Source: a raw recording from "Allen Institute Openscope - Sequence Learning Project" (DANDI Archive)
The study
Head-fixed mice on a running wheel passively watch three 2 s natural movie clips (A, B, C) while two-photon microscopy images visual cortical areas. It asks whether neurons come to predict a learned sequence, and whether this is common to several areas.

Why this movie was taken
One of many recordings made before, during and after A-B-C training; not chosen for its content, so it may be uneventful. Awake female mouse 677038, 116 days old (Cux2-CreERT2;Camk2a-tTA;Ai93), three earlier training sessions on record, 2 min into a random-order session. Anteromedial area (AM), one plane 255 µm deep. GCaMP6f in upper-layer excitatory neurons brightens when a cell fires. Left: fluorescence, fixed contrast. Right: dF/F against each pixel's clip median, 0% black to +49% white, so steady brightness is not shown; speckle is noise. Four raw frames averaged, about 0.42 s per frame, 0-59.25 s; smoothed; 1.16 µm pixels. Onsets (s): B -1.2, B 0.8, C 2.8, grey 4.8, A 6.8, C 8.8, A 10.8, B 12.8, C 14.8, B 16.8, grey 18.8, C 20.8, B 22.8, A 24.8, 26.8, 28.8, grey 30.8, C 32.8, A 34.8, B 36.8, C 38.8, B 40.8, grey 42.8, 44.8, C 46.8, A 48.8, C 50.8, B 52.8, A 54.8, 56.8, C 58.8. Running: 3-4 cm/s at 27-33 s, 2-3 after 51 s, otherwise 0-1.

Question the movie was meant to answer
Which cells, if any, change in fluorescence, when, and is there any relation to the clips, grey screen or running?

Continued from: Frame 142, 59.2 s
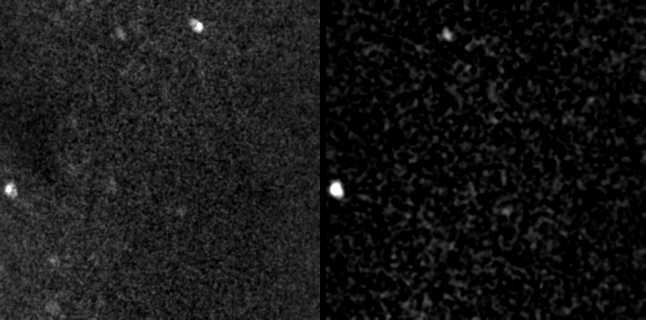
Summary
Excitatory neurons in upper-layer AM fire sparsely here, and activity passes among small, changing groups. Spiking lets calcium in, GCaMP6f brightens, and the signal fades as calcium is cleared, so most bursts last one to a few seconds. Four neurons were active in the first B (0.0 s), and other cells took over through later clips and grey. At 7.6 s the bright neuron of the close pair surged along with its branches. Some cells stayed active much longer: a cell near the field margin from late B into A (about 2-8 s), a cell below mid-field during running (about 27.7-32.8 s), and a neuron near the pair for about 7 s (33.2-40.3 s), which needs continued or repeated spiking. The same cells return: the one below mid-field also fired at rest (13.9-16 s) and in the second run. The broadest recruitment, about ten cells, came at 52.9-53.4 s as running resumed. It broke up from 53.8 s, although running continued, and a lateral-edge neuron dominated at 59.2 s.

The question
The movie answers partly. It clearly shows which cells change and when: compact somata brighten at 0.0, 22.3, 39.5 and 59.2 s against a quiet population. It shows no convincing tuning to a clip or to grey; with five to nine repeats of each, no cell followed the clip order better than shuffled orders. The same lateral-edge cell is strong in the first B (0.0 s), weak 0.6 s into the third B (13.4 s), and strongest 0.4 s into C (59.2 s), having risen during A. The pair's lower cell is strong at 0.0 s but weak at 13.4 s. Running coincides with about twice as many active cells (3.9 against 1.8 per frame), and the tissue's structure does not shift with it. But two bouts, strong firing at rest (39.5 s) and the break-up in mid-run leave the link unproven; in other mice AM's average correlation with running is often negative during stimuli (PMC8967903).

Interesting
First, the lateral-edge neuron burst sharply seven times after the first frame (peaks near 19.3, 23.1, 25.2, 31.1, 43.3, 53.4 and 58.8-59.2 s), each time near a change of stimulus but before different clips and grey, and most changes drew no burst. A response to change itself is possible, but this is one cell picked out after the fact; many more switches would test it.

Second, single neurons stay active across several stimuli while their neighbours are quiet. Recurrent input or raised excitability could explain it. The persistence is fairly certain, its cause is not; targeted electrical recording would show whether spiking continues. The pair's upper neuron is bright throughout yet usually lacks dF/F. It can still surge, so its indicator is not saturated; high expression, altered calcium handling or tonic firing remain open, and a z-stack checking for indicator in the nucleus would help.

Third, diffuse fluorescence repeats a set course for each clip: up by 0.6 s after B onset and down near 1.5-1.8 s, a smaller rise and earlier fall in C, a decline through A, and nearly flat in grey. Clip identity and time predict about nine tenths of it. It adds equally over the blood vessel and labelled tissue, and has nearly the same course and size in the same mouse a week earlier, so stray screen light is much likelier than neuropil calcium. Playing the clips with the laser off would settle this.

